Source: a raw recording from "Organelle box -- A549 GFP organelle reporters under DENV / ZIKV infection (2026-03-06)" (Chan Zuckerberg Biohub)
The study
Live A549 human lung adenocarcinoma cells, each well carrying one GFP-tagged organelle marker, are imaged in 3D every 6 h on a spinning-disk confocal, in two uninfected wells, one Dengue-virus well and one Zika-virus well per marker.

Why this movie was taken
It is one field of the Dengue well C3 for the VPS35 marker (9 Dengue fields, 9 Zika, 17 uninfected), part of a collection for comparing organelles with and without virus; it was not chosen for what it shows. Left: GFP-tagged VPS35 (retromer / endosomes), a maximum projection that may not span the whole cell depth, reduced in size, gamma 0.7; the brightest parts can saturate. Right: label-free phase reconstructed from brightfield, one plane. No channel shows which cells are infected. Four frames, at 0, 6, 12 and 18 h after the first; filming began a few hours after virus was added, dose not given. 0.353 µm per pixel. Cells can move, divide or detach unseen between frames. Bleaching, drift and focus are uncorrected. Fields of one well may overlap and are not independent replicates.

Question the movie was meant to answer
Do the VPS35 signal and the cells' appearance change over 18 h in a Dengue-exposed well, and if so, how does this compare with the uninfected and Zika wells?

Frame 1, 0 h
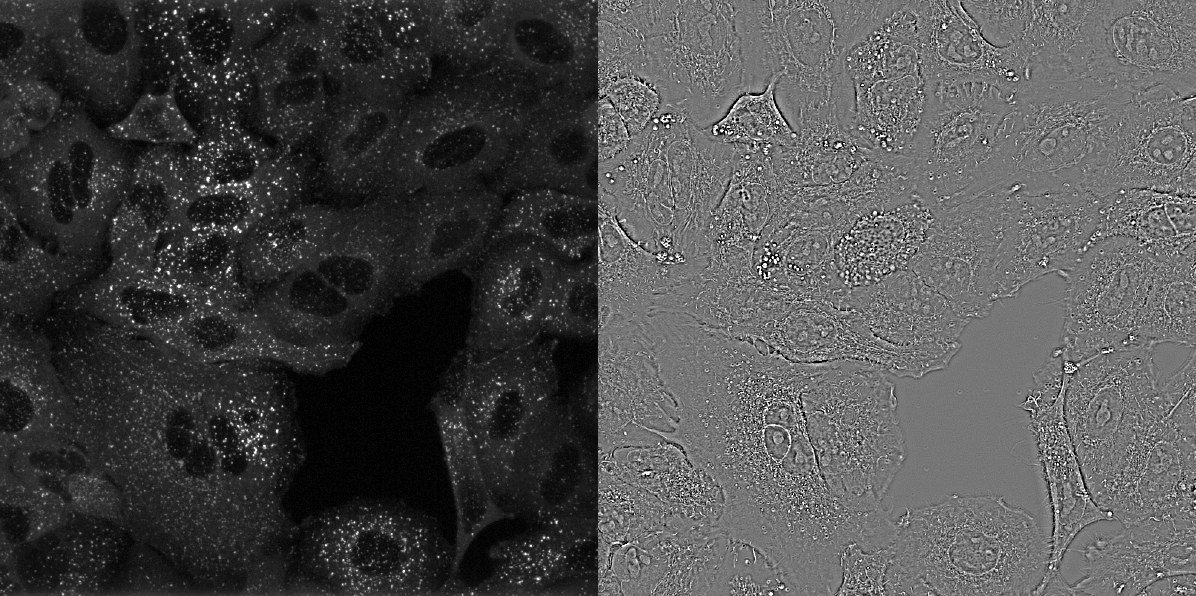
These A549 cells, a flat epithelial-like lung tumour line, use VPS35 as the scaffold of retromer, a cytosolic complex that Rab7 and the sorting nexin SNX3 recruit to endosomes [PMC6031384]. There, in other work, it gathers receptors into tubules bound for the Golgi or plasma membrane, sparing them from lysosomes. Dengue virus enters by endocytosis, fuses mainly from Rab7-positive late endosomes [PMC2592694] and replicates on remodelled ER, so the experiment asks whether exposure alters this endosomal pool over 18 h.

At the first time point, already a few hours after virus was added, retromer looks normally distributed: VPS35 forms discrete puncta, probably endosomes, over a dim cytosolic pool that leaves nuclei dark. Some cells carry dense, bright puncta and neighbours only faint ones, which could reflect differing tagged-protein level, cell thickness or endosomal load, and cannot identify infection. Beside the cell-free gap, one very broad cell holds three clustered nuclei and only fine puncta; a border in phase separates it from a gap-facing neighbour, which packs coarse, bright endosomes against its own nucleus. The cell below the gap rings its nucleus with puncta, as expected where microtubules gather endosomes centrally.

The layer is mostly spread and attached, with thin margins facing the gap. In phase, one cell is packed with refractile granules or vacuoles, perhaps stress or lipid storage, but widespread rounding or death is absent.

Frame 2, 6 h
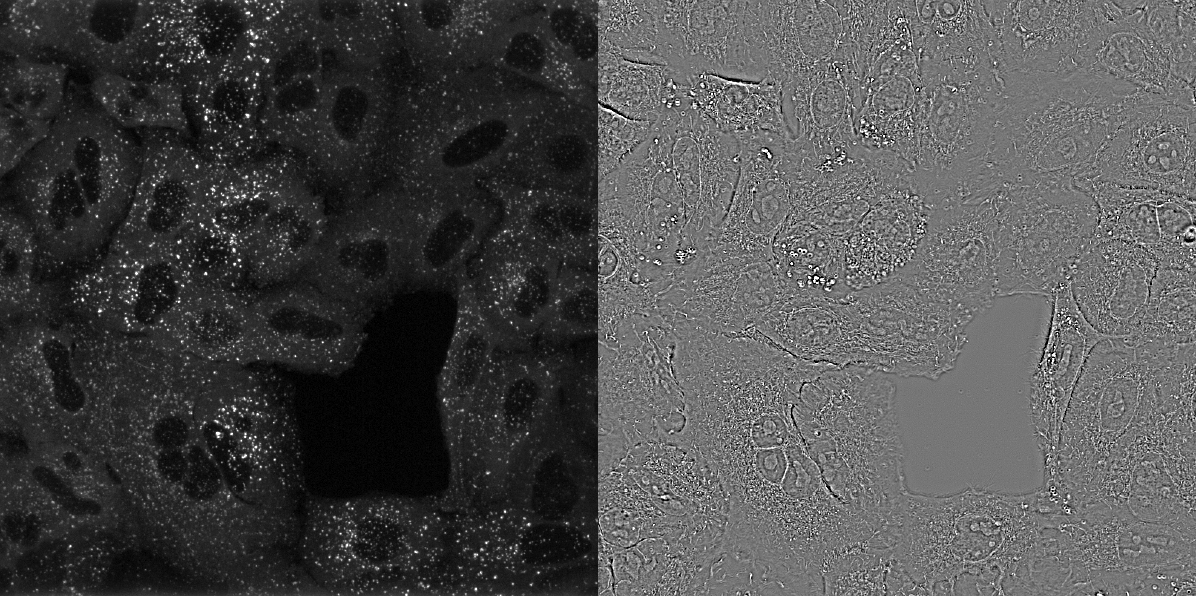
The cells around the gap are still migrating and spreading, so Dengue exposure has not visibly stopped their adhesion or motility. The gap loses about a sixth of its area, from roughly 3,800 to 3,200 µm², and its margins straighten, probably through lamellipodial crawling and perhaps tension along the edge. The cell below the gap has broadened into both lower corners. The thin, spindle-shaped cell along the gap's side now has its nucleus further up that edge, if it is the same cell, and the small space beside its lower end has closed. Elsewhere, the small angular cell in the upper part of the layer has spread into a broader shape.

Retromer shows no clear redistribution: VPS35 remains in discrete puncta, often near nuclei, with strong cell-to-cell differences and no general dispersal or swelling. The gap-facing neighbour still holds its bright endosomes against the nucleus, beside the cell with three nuclei. Puncta per cell area are unchanged, so exposure has not measurably altered how much retromer sits on endosomes. The granule-rich cell remains attached. None of this identifies infection.

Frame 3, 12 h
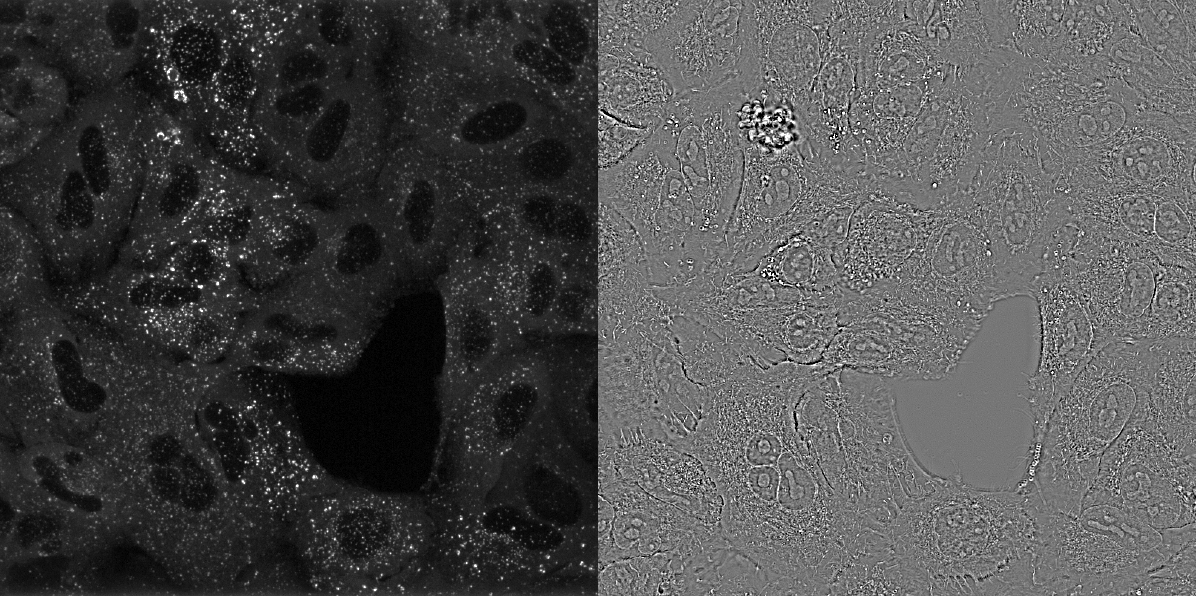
One cell has probably died, while the rest of the layer stays attached and keeps rearranging. In the upper part of the layer, a compact cluster of refractile blebs, about 20 µm across, now lies beside the site of the small angular cell, which is no longer recognisable. That cell is the likeliest source, and the fragmentation suggests apoptosis, although a dying cell could have drifted in. A single death could be background turnover and does not indicate Dengue damage.

Retromer now also outlines large vesicles around this corpse. VPS35 forms bright rings: the clearest, nearly 4 µm wide with a dark lumen, and a smaller one lie just outside the blebs, beside the nucleus of a puncta-rich neighbour, and a partial ring lies among the blebs. Rings of this size beside fresh debris are probably phagosomes or macropinosomes in a neighbour that has begun taking up fragments; in other cells retromer marks recycling tubules on macropinosomes [PMC8325962]. Swollen endosomes, or remnants of the dead cell, remain possible.

Elsewhere retromer stays punctate. In the cell left of the gap, VPS35 endosomes that were packed against the nucleus now spread toward the gap as its margin advances into the lower corner, probably because microtubule transport and cell spreading redistribute them together. The spindle-shaped cell on the opposite side has broadened, and the gap loses nearly another fifth of its area, to about 2,600 µm², so closure keeps its earlier pace. The granule-rich cell, if the same one, shows fewer large refractile granules and looks flatter, which argues against progressive deterioration.

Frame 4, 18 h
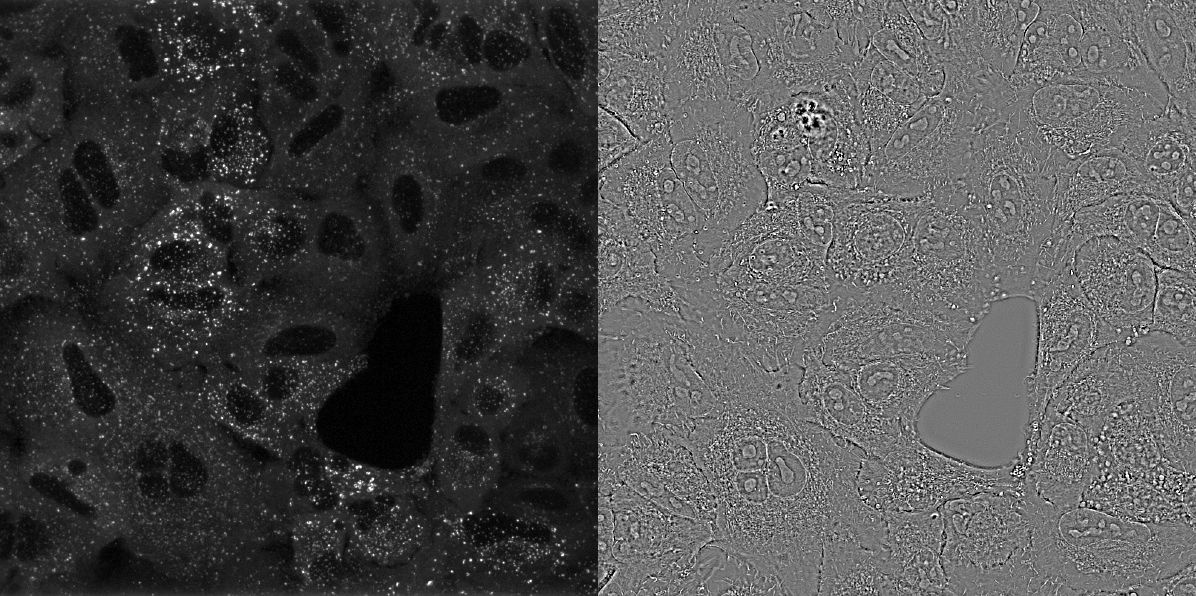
The layer closes the gap faster than in either earlier interval: it loses nearly 30% of its remaining area, leaving about 1,800 µm², as cells move into it and exchange positions. Cells with fine VPS35 puncta have pushed into the notch on the gap's left side, rounding its border. The coarse, bright endosomes that lay at the lower left margin now sit beneath the gap; probably their cell migrated there and squeezed the neighbour below, which looks more compact.

The layer may also be proliferating. Right of the gap, where one large nucleus lay at 12 h, two adjacent cells now carry much smaller nuclei and similar puncta, probably daughters of an unseen division, which would mean that a cell in this exposed well could still complete mitosis. The two small, adjacent nuclei in the notch could be another such pair, or cells that moved in.

The dead cell's remains have shrunk to a cluster with about a third of its former area, lying across the border between two living cells, with smaller fragments within the outline of one of them. The large VPS35 rings are gone. Neighbours may have taken up and partly digested the fragments, as airway epithelial cells can ingest apoptotic cells [PMC7448217], but a single phase plane cannot exclude debris lying on top or having floated off.

A densely granular cell now lies to the right of the gap, cause unknown; it carries few VPS35 puncta, but the cell in that place was already dim. Retromer otherwise remains punctate, with cell-to-cell differences as before. This field therefore gives no clear sign of a Dengue effect by 18 h.

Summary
These A549 cells use VPS35, the scaffold of retromer, on endosomes, where in other work it returns receptors to the Golgi or plasma membrane and spares them from lysosomes. From 0 to 18 h VPS35 stayed mainly in discrete puncta over a dim cytosolic pool, with large differences between neighbours and a steady density of 71–73 puncta per 1,000 µm² of cell. The exception came at 12 h, when VPS35 outlined a few large rings, up to nearly 4 µm wide, around a dying cell; they were gone at 18 h. Puncta also shifted with cells as the layer rearranged: the bright endosomes beside the nucleus of the cell left of the gap (0–6 h) lay nearer the advancing margin at 12 h, and a coarse, bright cluster sat beneath the gap at 18 h, probably in the same cell.

The cells stayed mostly attached and motile. The gap lost about half its area, from 3,800 to 1,800 µm², in every interval and fastest in the last, as cells spread and exchanged positions; its border rounded mainly from 12 h. One cell probably died by 12 h, leaving refractile blebs. By 18 h a cluster about a third as large lay across two living cells, suggesting, but not proving, uptake. One cell right of the gap probably divided between 12 and 18 h. No widespread rounding or death appeared.

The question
The movie answers partly. Within this field, all four frames show punctate VPS35 without general dispersal, swelling or collapse around nuclei. The densest upper-left group dims by about 16% by 18 h and bright puncta become somewhat sparser, but cell movement, focus or bleaching could explain that. Cell appearance changes through gap narrowing (0–18 h), one probable death (12 h), one probable division and local granularity, none attributable to Dengue. The other fields examined show no clear contrast: over 18 h puncta density changed by about 5% or less in two uninfected and two Zika fields, as here, and all four also lost more than half their cell-free area. A second Dengue field kept its puncta to 12 h, but its 18 h frame is out of focus. So few fields cannot exclude a modest effect. Nor does any channel show which cells are infected, so a response in a few cells, or one after 18 h, could be missed.

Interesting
1. One broad cell keeps three nuclei clustered together from 0 to 18 h, probably from failed cytokinesis, or perhaps from fusion. Multinucleation is fairly clear, its cause unknown. Uninfected fields also contain cells with several clustered nuclei, so Dengue need not be responsible. Membrane and DNA labels, earlier filming and counts across wells would test this.

2. VPS35 rings appear only beside the fresh corpse at 12 h, and the remains then shrink. Neighbours may be engulfing fragments, with retromer on the new phagosomes helping to recycle receptors; no ring as clear appeared among the candidates inspected in the other fields. The rings are clear, their identity moderately likely, retromer's role speculative. Confocal stacks every few minutes, with a pH-sensitive corpse label and VPS35 depletion, would test this.

3. Cells with many bright endosomes lie beside dim ones in every frame, perhaps reflecting lasting differences in tag expression or endosomal load. The variation is clear, its persistence in individual cells less so. Frequent tracking with endogenous VPS35 and Rab7 staining would separate these explanations, and staining for viral envelope or NS3 protein would test any link to infection.

